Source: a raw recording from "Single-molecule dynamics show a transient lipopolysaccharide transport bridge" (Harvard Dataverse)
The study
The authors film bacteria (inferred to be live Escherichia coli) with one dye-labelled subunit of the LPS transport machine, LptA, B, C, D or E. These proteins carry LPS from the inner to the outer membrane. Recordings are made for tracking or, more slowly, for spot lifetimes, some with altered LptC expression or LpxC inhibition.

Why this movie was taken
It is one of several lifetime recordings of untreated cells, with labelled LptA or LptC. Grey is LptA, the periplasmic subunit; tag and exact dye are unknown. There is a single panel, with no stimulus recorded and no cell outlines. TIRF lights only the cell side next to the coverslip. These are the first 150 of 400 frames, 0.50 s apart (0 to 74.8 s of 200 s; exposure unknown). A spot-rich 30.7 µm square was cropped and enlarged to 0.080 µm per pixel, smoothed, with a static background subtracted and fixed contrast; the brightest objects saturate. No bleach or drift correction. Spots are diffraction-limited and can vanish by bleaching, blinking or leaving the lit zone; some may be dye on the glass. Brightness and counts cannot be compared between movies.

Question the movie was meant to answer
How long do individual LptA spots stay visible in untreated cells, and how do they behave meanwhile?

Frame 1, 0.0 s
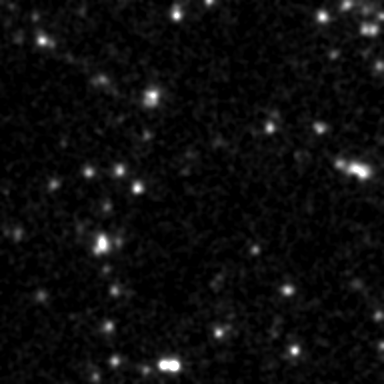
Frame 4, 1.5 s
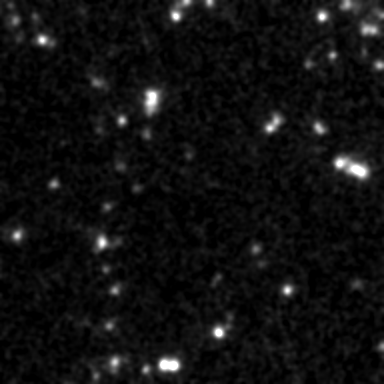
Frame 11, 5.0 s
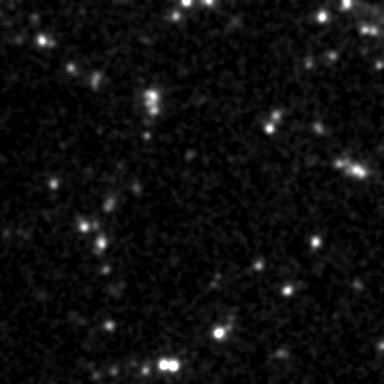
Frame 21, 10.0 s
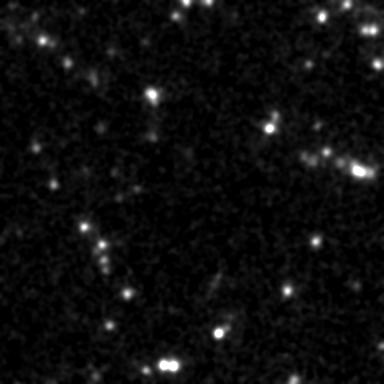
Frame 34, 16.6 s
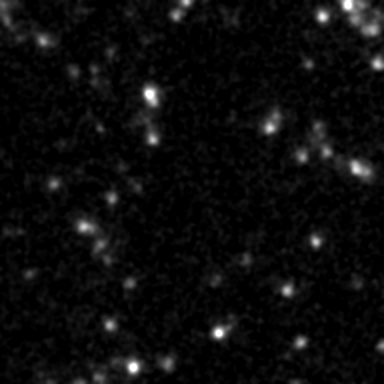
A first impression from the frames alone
Bright LptA spots often drop to a faint level that stays at the same place, sometimes for tens of seconds. Seen: at these sites the bright signal does not fall to background. A dim compact signal stays, or keeps returning, at what looks like the same position. The trio site and the site above the cluster still show it at 74.8 s. The bottom-centre site looks dark before about 25 s, brightens, falls at about 34 s and is still faintly lit at the end. The site beside the right-hand cluster is bright for about 37 s, then reappears faintly in many frames from 48.7 to 74.8 s. The right-of-centre site keeps a dim spot for only a few seconds. The notes treat most of these as complete losses. Inference: the faint level could be a second LptA higher in the evanescent field, a low-emission dye state, or a bridge repeatedly visited for less than one exposure, giving a low time-averaged signal. The last would be a new way to see fast sampling. A lifetime threshold set above this level would count dimming as release.

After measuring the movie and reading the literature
Some fixed dye spots dim before going dark
A small minority of motionless glowing spots fall to roughly a quarter of their brightness and stay lit at the same place, most likely because the dye has a dim form, although the control that would prove this was not available.

The control that would decide this, the same dye on bare glass or in fixed cells, was not available, so the cause is inferred. The first reader noticed LptA spots that fade without vanishing and suggested a bridge sampled too fast for the camera.

The fall is real at three of five named places. At bottom-centre a site dark for 49 frames saturates, then drops within about two frames to 67±16 and stays lit to the end. Beside the cluster it goes dark, bright, then 58±14. The third trio member falls to 59±13. Positions agree within 8-27 nm. A fourth site dims for only seven frames. At the fifth the bright spot is 231 nm away, so it is probably two emitters. The faint level is continuous, and it is not frequent: 2 of 19 classified fixed losses in this movie, with 34 more unclassifiable.

Across six movies the loose count is 4 of 43 losses for LptA and 4 of 18 for LptC. No other LptA movie gives a clean example (0 of 3): one candidate was already lit before its bright phase and the other is displaced in cell traffic. Two clean LptC examples exist, both in one movie; one ends dark. LptA is therefore not needed for the fall.

Fixed spots with almost no moving label nearby dimmed in 3 of 7 losses, others in 5 of 54 (p=0.04). This favours dye behaviour, but it was tested after the fact on few events. Against a single dye state, the dim-to-bright ratio in unclipped spot wings varies from 0.16 to 0.42, and one LptC spot takes a second step down, which several dyes could do.

Noise limits the rapid-visit idea without excluding it. After correcting my calibration, visits would have to average under about 5-12 ms, at some 27 or more per second, if exposure is 0.5 s, which is unknown. Bottom-centre has more variance than predicted, within the calibration scatter. Such steady traffic of sparse labelled protein seems implausible.

Smoothing, enlargement and clipping cannot create the fall, since similar sites return to zero, but they make brightness ratios unreliable, and the crop and 150-frame excerpt hide how most dim periods end.

I favour a dim dye form (about 65%). Dim states of single rhodamines on glass are in print and lower-brightness photoproducts are a known tracking hazard; what remains is an instance in Lpt movies. A partial fall at a fixed position should not be scored as release without a dye control. The source paper was unreadable, so its handling is unknown.

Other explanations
1. Several dyes or an aggregate losing most emitters together: about 15%. For: variable ratios, the second step at other5 (114,275). Against: about three-quarters lost within one or two frames; (309,341) goes bright, dim, dark.
2. Bridge visited for less than one exposure: about 4%. The noise test limits it but does not exclude it. My first calibration included a misplaced reference and a duplicate; repeated without them (8 segments at 7 spots, wide scatter), frame-to-frame variance was trio 148 vs 141 expected, beside 117 vs 141, bottom 239 vs 149 (bootstrap 89-194, reference scatter 57). If exposure is 0.5 s, mean visits would be at most about 5 ms (trio, beside) or 9 ms (bottom), at 36-58 or more visits per second; total variance loosens this to about 9-12 ms and 27-30 per second. Simulated 50 ms visits (sd 39, 11% of frames below 15) would be seen. Steady fast arrival of sparse labelled LptA for 30-70 s is implausible (inference), and LptC shows the same fall.
3. Second LptA higher in the evanescent field: about 8%. Needs co-arrival within about 30 nm at bottom-centre and beside; not excluded at trio.
4. Pre-existing dim spot plus bright neighbour: likely at above-cluster and other3 (224,131); elsewhere unlikely (0.017 expected in main).
5. Change of dye orientation: a version of the dim-dye account, not separable here.
6. Processing artefact: not the cause of the fall, because identically processed sites return to 0 (229,237; 287,290), but it distorts ratios.

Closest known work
Nearest: PMC10821931 (opened, keyword passages). Single rhodamines on glass form 'dim' emissive states with several intensity levels, attributed to rotation and N-dealkylation. Same: one emitter with a discrete lower level. Differs: free known dyes on glass. Left as new: only that a similar fall occurs in Lpt lifetime movies, in a minority of fixed spots.
PMC11543600 (opened): dimmer photoconverted dyes are a hazard for single-particle tracking; partial bleaching of multi-dye conjugates is described, which matches rival 1. Differs: other dyes, FCS and STED, blue-shifted detection.
PMC8154212 (opened, keyword passages): rhodamine dealkylation, including HaloTag conjugates. Differs: ensemble; dye here unknown.
PMC3774629 (abstract only): non-specifically bound dye gives immobile spots in tracking.
No Lpt paper found reporting this, but the source paper itself was unreadable.

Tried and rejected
First script failed (missing module). The first loss survey was contaminated by mobile spots, clusters and a large bright object in other2; replaced by a check. The variance calibration of a check used one wrong position and one duplicate; its tighter limits (about 2 ms) are withdrawn in favour of a check. Rejected: recurring faint level; shared position at above-cluster; one common dim ratio (wings 0.16-0.42); other3 as an LptA repeat. Brightness tiers among fixed spots (about 40, 80, 120, 220) were not pursued because of clipping. The other4 survey found no dim event in 9, and several of its 'dark' losses lie in cell traffic, so they may be movement and not bleaching. Several literature searches returned mostly unrelated papers.

